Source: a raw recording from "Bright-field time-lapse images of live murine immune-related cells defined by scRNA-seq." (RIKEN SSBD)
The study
The depositors filmed single live mouse cells without labels, isolated each with an automated cell picker and profiled it by single-cell RNA sequencing, which gave its type. One set covers three cell lines (T cell, leukemia, hematopoietic progenitor); the other covers primary CD4+ T, CD8+ T and B cells from blood.

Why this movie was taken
It is one of many recordings in a collection pairing bright-field movies with sequencing-defined cell types; it was not chosen for a particular event. It shows one cell typed as the T cell line, apparently imaged in a mixture of the three lines (inferred from the file name). No treatment, stimulus or control is recorded; medium, temperature and substrate are unknown. Greyscale transmitted light, Nikon Ti2-E, 20x objective, one focal plane; brightness is optical contrast and depends on focus, not a reporter. 30 frames, 1 min apart, 0 to 29 min. The field is 32 x 32 µm, enlarged 4x from 100 x 100 pixels (0.08 µm per pixel as shown), with fixed contrast and no frames dropped or averaged. The crop appears re-centred on the cell in each frame, so travel across the dish cannot be read. Any other cell in view is of unknown type.

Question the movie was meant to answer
What do the shape, outline and internal texture of a live cell of this type look like in label-free images, and how, if at all, do they change over 29 min?

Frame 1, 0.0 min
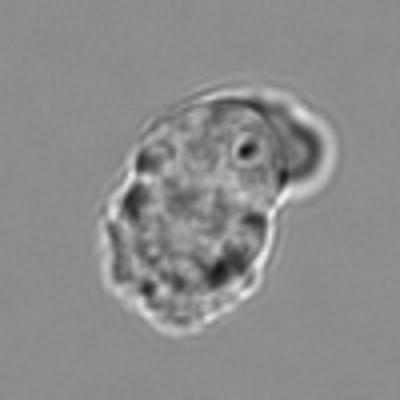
This is a single living lymphoid cell, later typed by its RNA as the T cell line. A T cell's shape is set by a balance: a thin actin-myosin cortex under the membrane pulls inward against cytoplasmic pressure, while actin polymerisation pushes the edge outward. Where the cortex weakens or detaches, pressure can lift the membrane into a bleb; if actin reassembles beneath it, myosin can pull it back. In other cells a bleb grows for about 10-30 s and is retracted over 1-2 min (PMC4632591). Primary cytotoxic T cells did not bleb until the actin nucleator Arp2/3 was reduced, and then switched to bleb-led amoeboid movement (PMC7028084). With no stimulus recorded, the movie probes how this cell's outline and interior behave over half an hour.

The cell is already polarised rather than round, about 20 µm long and 13 µm wide. At one end it carries a smooth bulge reaching about 4 µm beyond the body, clear of granules and separated from the granular cytoplasm by a curved boundary. That suggests a bleb, though a lamella lifted out of focus or an early sign of injury would look similar in one frame. The opposite end is lumpier, with dense granules or vesicles near the periphery, including one large dark body. The mottled centre probably includes the nucleus, but no nuclear envelope is clear. A compact, ringed body near the bulge may be a vacuole or lipid droplet. The continuous outline and retained internal texture suggest an intact cell, without proving it healthy.

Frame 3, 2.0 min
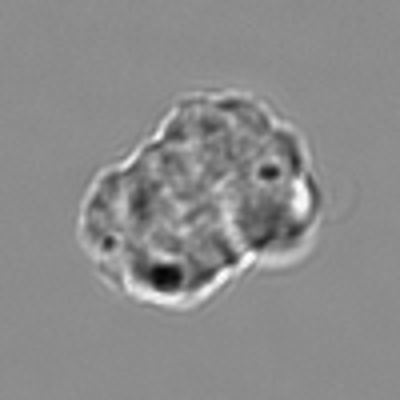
The T cell keeps its clear bulge at one site while the whole cell turns, then takes most of it back by 2 min, so the bulge is a short-lived protrusion and lasting injury is less likely. Between 0 and 1 min the ringed body, the large dark body near the other end and the clear lobe all swing the same way by about 20-25°, so the lobe has probably not travelled around the surface. It has narrowed, and a notch now sets it off from a smooth shoulder. By 2 min, after about 10° more turning, the clear zone has largely gone and textured cytoplasm reaches close to a lumpier edge, with only a blurred fringe left at the lobe's site. Probably cytoplasm filled the lobe or rebuilt cortex drew it back, although some rolling may contribute.

Behind this end, a bright line about 3–4 µm long runs inward from the concave neck at 1 min and persists, fainter, at 2 min. It could be a membrane fold, a constricting cortical band or an indented nucleus. The opposite end also bulges by 2 min, giving the whole cell a lobed outline, while the ringed body stays in the protruding end.

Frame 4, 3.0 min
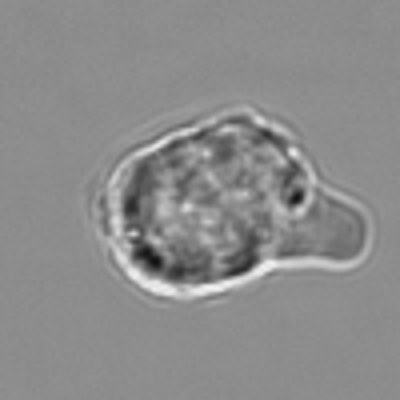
The T cell has pushed out a new, larger protrusion from the same end within one minute, while the rest of the cell has rounded up. The smooth, blunt lobe extends about 5 µm past the granular body and is about as wide. Its interior is nearly uniform, so fluid cytosol has entered while granules stayed behind; the ringed body sits at its base. This fits a pressure-driven bleb: the cortex probably contracted around the body and forced cytosol through a weak spot. An actin-filled pseudopod can also exclude organelles, and without an actin marker the two cannot be separated.

The opposite lobe has drawn in and the body's outline is smoother, as expected if contraction there fed the protrusion, though rolling could contribute. The internal bright line is no longer visible, favouring a transient fold or constriction over a lasting structure. Repeated protrusion here suggests a persistently weaker or more active cortex at this end; whether the cell moves that way cannot be read.

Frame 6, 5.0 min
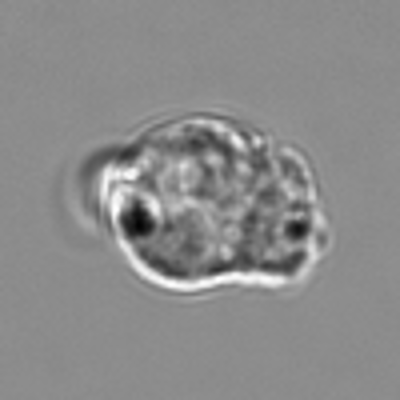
The T cell took back or filled its large clear bleb within a minute, then became lobed again, so its surface is still cycling between expansion and contraction. At 4 min the cell is nearly round, about 16 by 15 µm. Where the lobe had been there is only a shallow, granular cap, set off by a curved internal boundary and a notch at the margin. Rebuilt cortex probably pulled the membrane in while organelles moved into what remained, though rolling could hide part of a lobe.

By 5 min this end extends again, filled with granular cytoplasm and bordered by concavities on both flanks, with a small bleb at its tip. The concavities may mark a contracting cortical band. The opposite end now carries a blurred crescent reaching about 3 µm out, probably a bleb lying outside the focal plane. Weak or contracting cortex is then not confined to the end that bulged first. The dark body at the crescent's base can be followed from the first frame and is probably a vesicle or lipid droplet, but focus may exaggerate its darkening. The line from it to the ringed body has turned by about 80° since then while the two stay 10–13 µm apart, so the cell has been turning in place as it changes shape.

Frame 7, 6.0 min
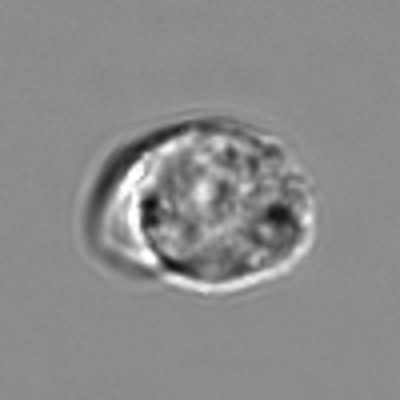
The T cell has switched its main protrusion to the opposite end. The blurred crescent seen there at 5 min is now a broad, clear lobe reaching about 4 µm beyond the granular body and wrapping much of that side. Meanwhile the first end has drawn in: its flanking concavities and small tip bleb are gone, and the granular body is nearly round, about 14 µm across. One contractile cortex around shared cytosol could explain both changes, with tightening at one end driving fluid through a weak spot at the other, though rolling could also bring a hidden lobe into view.

The granules stop at a sharp, curved boundary at the lobe's base, which is probably the old cortex left behind when the membrane lifted. This strengthens the bleb reading over mere blur, but an actin-rich lamella remains possible. The large dark body near this end now looks smaller and lies against that boundary; a shift in depth could explain this without any loss of contents.

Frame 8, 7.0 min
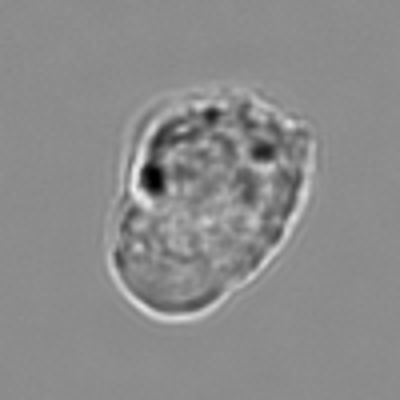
The T cell has largely lost its clear side lobe within a minute and now extends a blunt, finely granular lobe from the adjoining flank, lengthening again to about 20 µm. The two large dark bodies serve as landmarks: they stay 9–10 µm apart and the line between them turns by less than 20°, while the cell's longest reach swings by about 80°, so in-plane rotation alone cannot explain the new lobe, though rolling might. Rebuilt cortex probably tightened around the old bleb, of which only a thin pale margin remains, while pressure found an outlet beside it.

A sharp notch, bordered by the darker of the two bodies, separates the lobes and may mark contractile cortex. Fine-textured cytoplasm fills most of the new lobe, with a smoother cap at its tip, so organelles followed the fluid or the whole flank was displaced. The coarser granules remain at the other end, where the margin is uneven. The notch-side dark body is compact and intense again, supporting a focus change rather than lost contents at 6 min.

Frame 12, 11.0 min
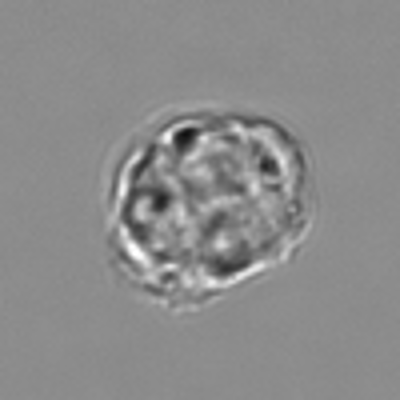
The T cell pulls in its large lobe, briefly blebs on the opposite side, then becomes nearly round, about 16 µm across. At 8 min the lobe is narrower and mostly granular, with a clear cap still at its tip. By 9 min it has withdrawn, leaving a ragged, granular margin, probably surplus membrane crumpled by myosin pulling on rebuilt cortex; small new protrusions could look similar.

A clear bleb about 2–3 µm long appears meanwhile beside the far dark body, widens by 10 min and is no longer distinct at 11 min. That body can probably be followed back to the ringed one of the first frames, so the end that bulged at 0 to 3 min is blebbing again, which suggests that its cortex stays easy to lift. Withdrawal at one side and outflow at the other again fit pressure shared through the cytosol. The dark body stays at the bleb's base, consistent with cytosol passing where organelles are held back.

Folds remain around the rounded cell. The formerly notch-side body looks dimmer and lies further inward, while a marginal dark band looks more compact; rolling or focus could explain both, making the landmarks less secure.

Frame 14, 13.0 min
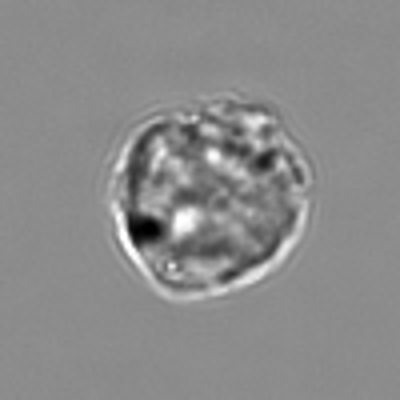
The T cell has paused its large blebbing and rounded up under what is probably a more evenly tensed cortex, holding about 16 µm across for two minutes. By 12 min the loose folds that fringed the margin at 11 min are mostly gone, leaving a thin, smooth contour with a small ruffle at one side. The surplus membrane was probably drawn flat or gathered elsewhere, although rolling or refocusing could hide some folds.

By 13 min that ruffle has become a lumpy, granular cap reaching about 1–2 µm out, while the opposite margin stays smooth and slightly angular. Unlike the earlier clear lobes, this cap is textured throughout, fitting crumpled membrane, actin ruffles or clustered small blebs better than one cytosol-filled bleb.

Inside, one dark body becomes intense at the margin, beside a bright spot, while another seen at 11 min is no longer distinct. Organelles may be shifting in depth as the cell rolls; new vesicle contents or fusion cannot be inferred.

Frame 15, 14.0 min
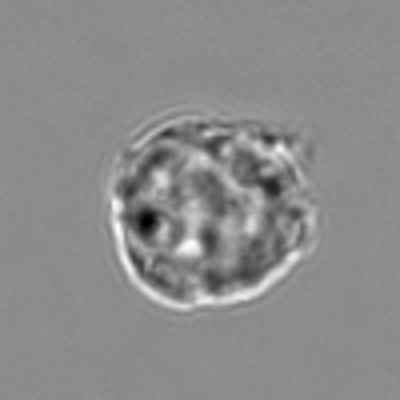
The T cell keeps its rounded form, about 16 µm across, while its wrinkled surface is rearranged. The lumpy cap has flattened, and loose folds now spread along that margin and down the adjoining flank, where a small looped protrusion of about 1–2 µm appears. The opposite side has lost its angular corner and become a smooth arc with one tiny notch. Cortical tension has probably drawn the cap in without smoothing the whole surface, though rolling could carry folds around the edge.

Two dark bodies that probably match those at 13 min stay about 10 µm apart, but the line between them turns by roughly 15°. The bright spot shifts more around its dark neighbour, so rigid in-plane rotation is not enough; rolling or cytoplasmic movement probably contributes. The marginal dark body now looks round and detached from the edge.

A curved line about 7 µm long now crosses the interior below the wrinkled side. It may be a nuclear edge or an overlying membrane fold, and one frame cannot decide.

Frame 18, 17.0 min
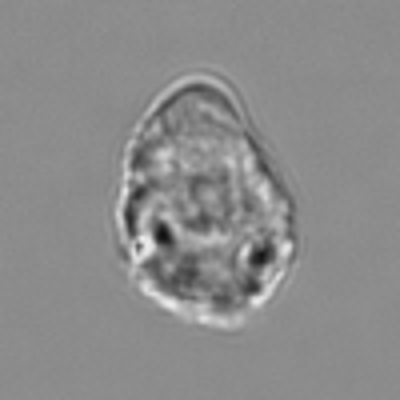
The T cell ends its rounded pause and polarises again, lengthening from about 16 to 20 µm or more within two minutes. It starts at 15 min with a blurred, clear bleb over a bright, curved edge, probably the old cortex. By 16 min granular cytoplasm has advanced into a tapered end with only a small clear tip, suggesting that pressure opened the bleb and contraction behind pushed the contents after it. Most of the loose folds on the other flank have gone, so surplus membrane may have supplied the new surface. Along the long flank beside the lobe, a faint double line stands about 2–3 µm off the cell at 16 min and is gone a minute later; it is probably a thin fold, lamella or bleb outside the focal plane.

By 17 min the tip is broad and blunt, with finely textured cytoplasm beneath it. The lobe has swung by roughly 40°, and the line between the two dark bodies by about 35°, while they stay about 8 µm apart. The whole cell has therefore probably turned carrying one lobe, rather than making a new one.

The curved line seen at 14 min cannot be followed, favouring a transient fold over a nuclear edge, though refocusing could hide either.

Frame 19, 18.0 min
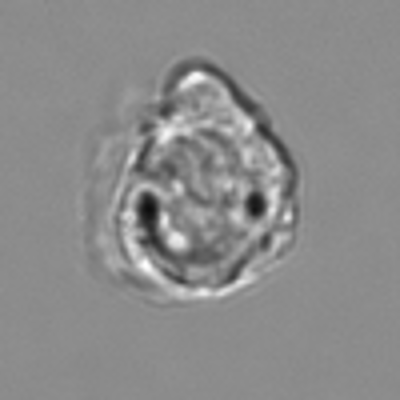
The T cell is drawing in and narrowing its broad lobe, and a thin protrusion is probably opening on one flank. Measured from the two dark bodies, the lobe's end has come back by about 1–2 µm while the opposite end lies slightly further out, so contents may be returning to the body. The lobe now tapers to a coarsely granular tip beyond a notch, with a bright arc across its base, consistent with cortex tightening there as organelles fill the former bleb. Along the notched flank, a faint, uneven crescent reaches 3–4 µm beyond the sharp margin. Allowing for the cell's turning, this is the flank that carried the faint double line at 16 min, so membrane has probably lifted there twice. It is fainter and patchier than the 5 min crescent, so a thin lamella is as likely as an out-of-focus bleb.

The tip's rim has reversed contrast, suggesting that the lobe changed height, so some narrowing may be tilt. The two dark bodies remain 8–9 µm apart while their line turns back by about 15°.

Between them lies a rounded region about 10 µm across, partly bounded by curved lines. It could be the nucleus, which is large in lymphoid cells, but the arc at the lobe's base could equally be old cortex.

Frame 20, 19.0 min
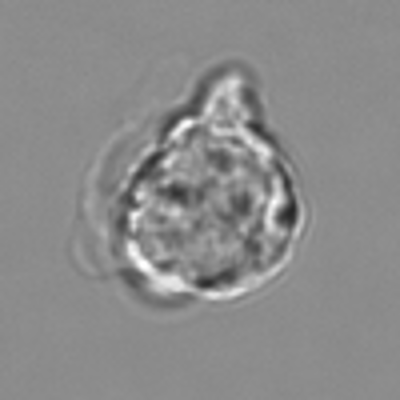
The T cell has squeezed its broad lobe into a narrow knob while its body rounds to about 14 µm. The knob is still nearly 5 µm long, but its base has shrunk from about 9 to 4–5 µm, and a bright line across the neck continues the body's contour. Cortex probably tightened there and pushed contents back, though tilt could narrow the profile. In migrating T cells, a trailing uropod can look similar, but travel is unreadable here.

The flank crescent has sharpened into thin, overlapping arcs 3–4 µm out. It has not filled into a clear lobe as the 5 min crescent did, so several out-of-focus blebs or a thin, folded lamella now seem as likely as one bleb. Away from the knob, next to these arcs, a second blurred crescent about 2 µm deep lies over a bright arc of the body's edge. This is the pattern of the 15 min bleb, so pressure is probably finding another outlet as the knob is squeezed.

One dark body is no longer distinct, and another lies at the margin, perhaps its partner displaced about 2.5 µm. With the interior contrast rearranged, rolling or a height change is likely. The rounded central region is lost too, leaving the nucleus unconfirmed.

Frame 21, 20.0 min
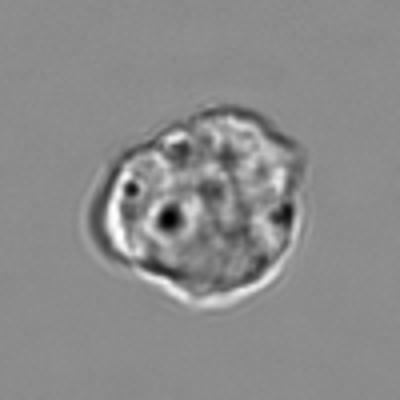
The T cell has withdrawn its narrow knob within a minute and broadened on the flank that carried the blurred crescents, returning to a compact, lumpy form about 16-17 µm across. Only a low shoulder and a small, blurred corner remain near the knob's site. The cortex there probably contracted and returned cytosol and organelles to the body. So brief a knob is less like a stable uropod, although tilt could hide part of it.

The scalloped veil on the flank is gone. Measured from the dark body at the opposite margin, the body's bright contour on this side lies about 1 µm further out, and a smooth, blurred rim free of granules extends about 2 µm beyond it. This matches the bleb pattern at 15 min, so a broad, shallow bleb has probably replaced the thin folds, with the cortex still in place beneath it; rolling could also bring it into view.

A large, intense dark body now lies about 9 µm from the marginal one, matching the earlier pair's spacing. The body missing at 19 min was therefore probably out of focus rather than lost. A smaller, newly distinct one near the flank may likewise have come into focus.

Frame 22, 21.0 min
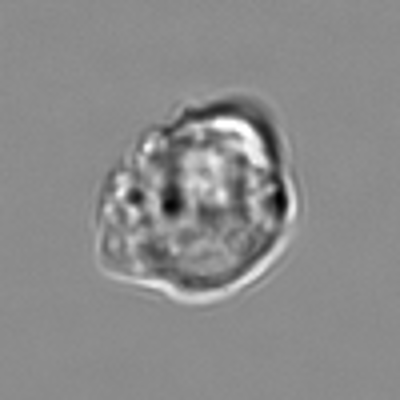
The T cell stays compact, about 16–17 µm across, but its smooth and crumpled sides have largely traded places. The flank that had a clear, blurred rim at 20 min now carries small, granular bumps, and a blunt corner at one end of it reaches 1–2 µm further out than before. Cortex rebuilt there is probably contracting and bunching up spare membrane, though clustered small blebs would look similar. Near the former knob, the blurred corner has merged into a broad, smooth dome beside the marginal dark body. The margin here has not moved outward, but a bright inner arc with a dark, granule-free rim about 2 µm wide has appeared, the same pairing as in the 15 min bleb. Membrane may have lifted here as the other side crumpled, making a shallow bleb.

The other flank has lost its own arc and rim, so the cell may instead have rocked, changing which edge lies out of focus. The large and marginal dark bodies keep their spacing and orientation, ruling out much in-plane rotation. The smaller one moves about 1 µm closer to the large one and turns nearly 30° around it, which suggests tilt or local cytoplasmic movement.

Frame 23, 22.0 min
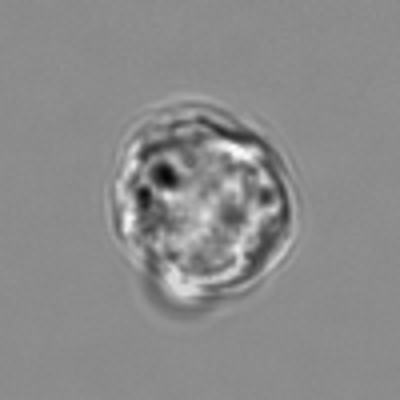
The T cell has drawn itself into a rounder form, about 14–15 µm across, while a new bleb is probably opening near the former blunt corner. That corner has gone, the bumpy flank is smoother and the opposite dome has flattened, consistent with cortex tightening around much of the cell. Nearby, a blurred crescent reaches about 2 µm beyond a bright inner arc, resembling the starts of clear lobes at 5 and 15 min. The 18 min crescent did not become one, however, so a thin lamella or tilt remains possible.

The large dark body and the probable marginal one stay about 8 µm apart, but their line turns by nearly 15° while the smaller body swings about 55° the other way around the large one. Rolling or cytoplasmic movement must contribute, and the marginal body now lies inside the edge. A curved band borders a central region roughly 10 µm across; it may be the nucleus, or cytoplasm inside retained cortex.

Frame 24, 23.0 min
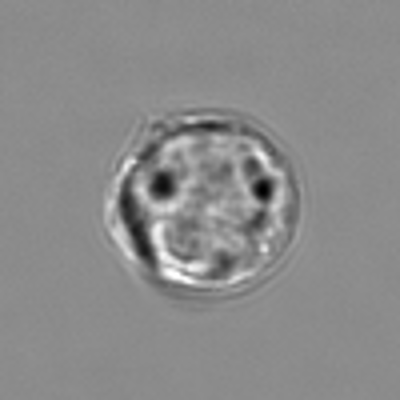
The T cell settles into its roundest form yet, about 15 µm across, and the bleb suspected at 22 min has not grown into a clear lobe. Only a faint remnant of that crescent is left. Beside it, the adjoining flank now has a clear peripheral zone about 2 µm wide, ending in a small pointed fold, while granules stay inside an inner boundary. Cytosol may have spread sideways beneath lifted membrane as the cortex tightened, but slack membrane or a thin lamella would look similar. With the 18 min case, this makes a blurred crescent a poor predictor of a large bleb.

The two main dark bodies stay about 8 µm apart and their line turns only about 10°. The smaller body is no longer distinct and the formerly dim one is now intense, so the cell has probably tilted or its organelles have shifted in depth. The inner curved line now lies on a different side of the central region, which suits a fold or cortical boundary at least as well as a nuclear edge.

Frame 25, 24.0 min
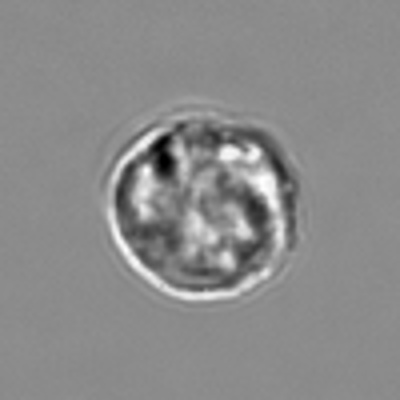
The T cell holds its round form for another minute, at about 14–15 µm across, with no large bleb, so the contractile cortex is probably still in control of its outline. The clear zone beneath the lifted flank and its pointed fold have gone, leaving a smooth margin with granular cytoplasm closer to it. Rebuilt cortex may have pulled the membrane back, or cytoplasm may have filled the gap. On the opposite flank, a thin, uneven flange now reaches about 1 µm beyond the body's bright contour, probably a small fold or ruffle, although rolling could have brought it into profile.

The interior changes much more than the outline. One dark body lies about 2 µm from its probable earlier position, now elongated toward the margin, while its partner is no longer distinct and bright patches occupy that side. With contrast altered throughout, a roll or change in height is more likely than loss or fusion of organelles. The inner curved line has vanished too, so it still cannot be taken as a nuclear edge.

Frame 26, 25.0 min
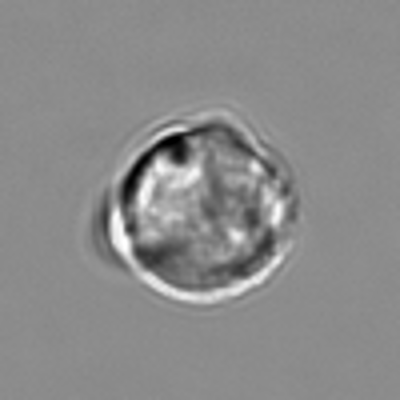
The T cell keeps its rounded body for another minute, about 15 µm across, but its surface is active again on two sides. On the flank opposite the flange seen at 24 min, a blurred crescent now reaches 1.5–2 µm beyond the body's bright contour. It is probably a shallow bleb outside the focal plane, with the body's cortex still intact beneath it, though a thin lamella would look similar. Earlier crescents went either way, so this does not yet show that the pause is ending.

The flange has shrunk to a small, irregular hump beside a break in the bright contour, and the adjoining margin has flattened to a blunt corner. Uneven cortical tension could produce this, as could tilt.

The dark body shifts little more than 1 µm but now merges with a dark band along the membrane, while the bright patches across the cell have mostly faded. The organelle may be pressed against the cortex, but a height change could also make the margin darken and seem to join it.

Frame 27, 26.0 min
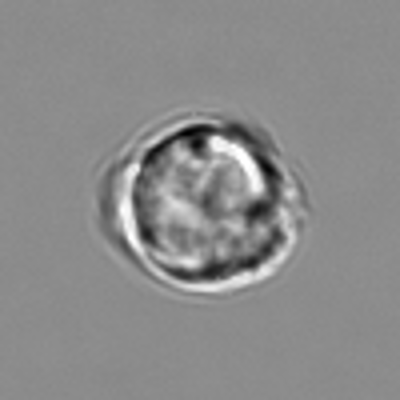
The T cell now has raised zones on two opposite flanks, with the granular body held between them at about 14 µm across, so its rounded pause may be ending. The blurred crescent has lasted a second minute, widened slightly to 2–2.5 µm and spread further along its flank. The body's bright contour continues beneath it, consistent with membrane lifting off an intact cortex, though a thin lamella still fits.

On the other side, the hump and flattened margin have become a low dome. A new bright arc about 6 µm long lies roughly 2 µm inside its edge, probably old cortex under a second shallow bleb. It could also be a membrane fold, or an edge brought into focus by tilt. If both are blebs, shared pressure is escaping at two weak places rather than one.

The dark body looks compact and separate from the marginal band again, so its merging at 25 min was probably a focus effect. A second, about 7 µm away, has become distinct, perhaps its missing partner.

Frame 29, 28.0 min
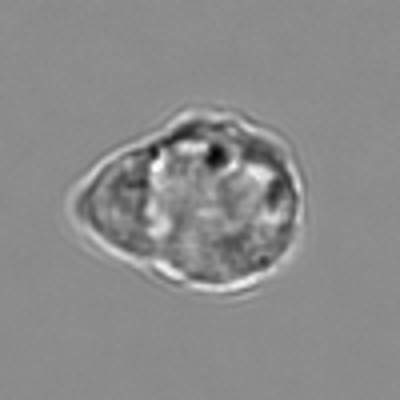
The T cell ends its pause and elongates again within two minutes, to about 19 µm, with the crescent that appeared at 25 min growing into its main lobe. At 27 min the cell is lemon-shaped: the crescent has become a smooth, clear bleb over the old body contour, while the opposite dome is a ragged, finely textured protrusion reaching about 3–4 µm out. By 28 min that ragged side has drawn into a smooth arc, and the other end is a tapered, granular lobe nearly 7 µm long. Cortex probably tightened over the losing side and drove cytosol and organelles into the winner, though tilt could hide some of the lost protrusion.

Broken bright patches cross the lobe's base, level with slight concavities in the outline. They may be old cortex, now disrupted enough to let granules through, or the border of the evenly textured region behind, possibly the nucleus. The two main dark bodies now lie about 5–6 µm apart, so organelle movement or tilt contributes.

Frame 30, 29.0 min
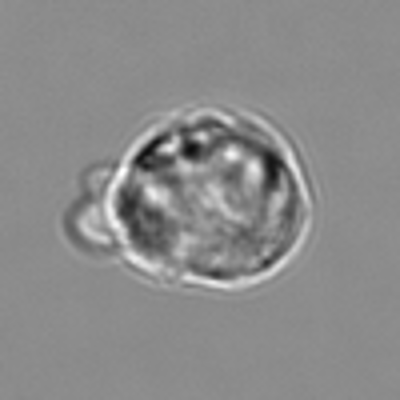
The T cell takes back its granular lobe within a minute and rounds to about 16 by 14 µm, while two small blebs probably emerge at the former tip. The lobe's margin has become a smooth, bright arc about 2–3 µm further in, with granules behind it. Outside lie blurred, rounded, clear protrusions, one reaching about 3.5 µm and its neighbour about 2 µm. Rebuilt cortex probably contracted and returned organelles to the body, while pressure lifted membrane at two weak spots; remnants of the old lobe or tilted folds would look similar.

The elongation at 28 min was therefore transient. The bright patches across the lobe's base have broken up, favouring a temporary boundary over a nuclear edge, although the dark bodies' altered contrast suggests some tilt.

Over 29 min, the cell has repeatedly alternated between lobed and rounded forms, keeping a bounded, granular body throughout. This fits an active cortex in an intact cell, but neither the trigger nor any resulting movement is visible.

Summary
A T cell's shape depends on an actin-myosin cortex holding in pressurised cytoplasm. Where that cortex weakens or detaches, membrane can lift as a clear bleb; rebuilt cortex can then pull it back. This cell's behaviour fits that cycle, although neither actin nor pressure was measured.

The cell began elongated, with a clear bulge (0–1 min), and pushed out a larger clear lobe at the same site by 3 min, turning in place by about 80° over the first 5 min. Its main protrusion moved to the opposite end at 6 min and became a granular lobe on the adjoining flank at 7 min. That lobe withdrew by 9 min as the first end blebbed again, and the cell stayed nearly round at 11–14 min. A clear bleb at 15 min was followed by granular elongation at 16–17 min; the lobe narrowed to a knob by 19 min and was gone by 20 min. A second, rounder phase (22–26 min) ended in brief elongation at 27–28 min. At 29 min the body was round again, with two small blebs probably emerging.

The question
This movie answers the question partly. This T-line cell has a bounded outline, smooth in places and folded in others, and a mottled interior with a few compact dark bodies, probably vesicles or lipid droplets. It alternates between lobed forms about 18–21 µm long (0, 3, 7, 17, 28 min) and rounder ones about 14–16 µm across (12–13, 23–24 min), often changing within a minute. Clear protrusions are plainest at 0, 1, 3, 6 and 29 min. Internal texture changes too, but rolling and focus prevent separating organelle movement from optics. The nucleus is unconfirmed and travel is unreadable. The lobed behaviour should not be taken as typical of the line: three other T-line cells from the collection stay nearly round, with at most small bulges, while two leukaemia-line cells carry lobes and ragged folds. Shape alone therefore does not identify the type.

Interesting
1. One side often expands as another withdraws (5–6, 9–10, 27–28 min). Shared cytosolic pressure could couple them, and the return of blebs to the first end (0–3, 9–10 min) suggests a cortex that stays easy to lift there. Moderately sure of the pattern, less of the cause, because rolling could mimic it. Fast 3D imaging of membrane and myosin, with local or global myosin inhibition, would test this.

2. Clear blebs sometimes precede granular lobes (15–16, 27–28 min), so organelles may follow cytosol once old cortex breaks down. Yet the 22 min crescent faded. Fairly sure of the sequence, unsure of the mechanism. In primary cytotoxic T cells with reduced Arp2/3, blebs grew over about 19 s and retracted over about 32 s (PMC7028084), so one frame a minute could miss whole cycles. Imaging F-actin, membrane and organelles every few seconds would show whether cortex disassembly decides the outcome, and separate blebs from actin-driven lamellae.

3. Two rounder phases (11–14 and 22–26 min) interrupt the blebbing, and this cell is far more active than the other T-line cells seen. Slow changes in contractility, low Arp2/3 activity (control T cells in that study did not bleb), chance or stress could each contribute; early apoptosis is not excluded. Low confidence in any rhythm. Longer recordings of many cells with calcium, RhoA and caspase reporters, with and without adhesion, would distinguish these.

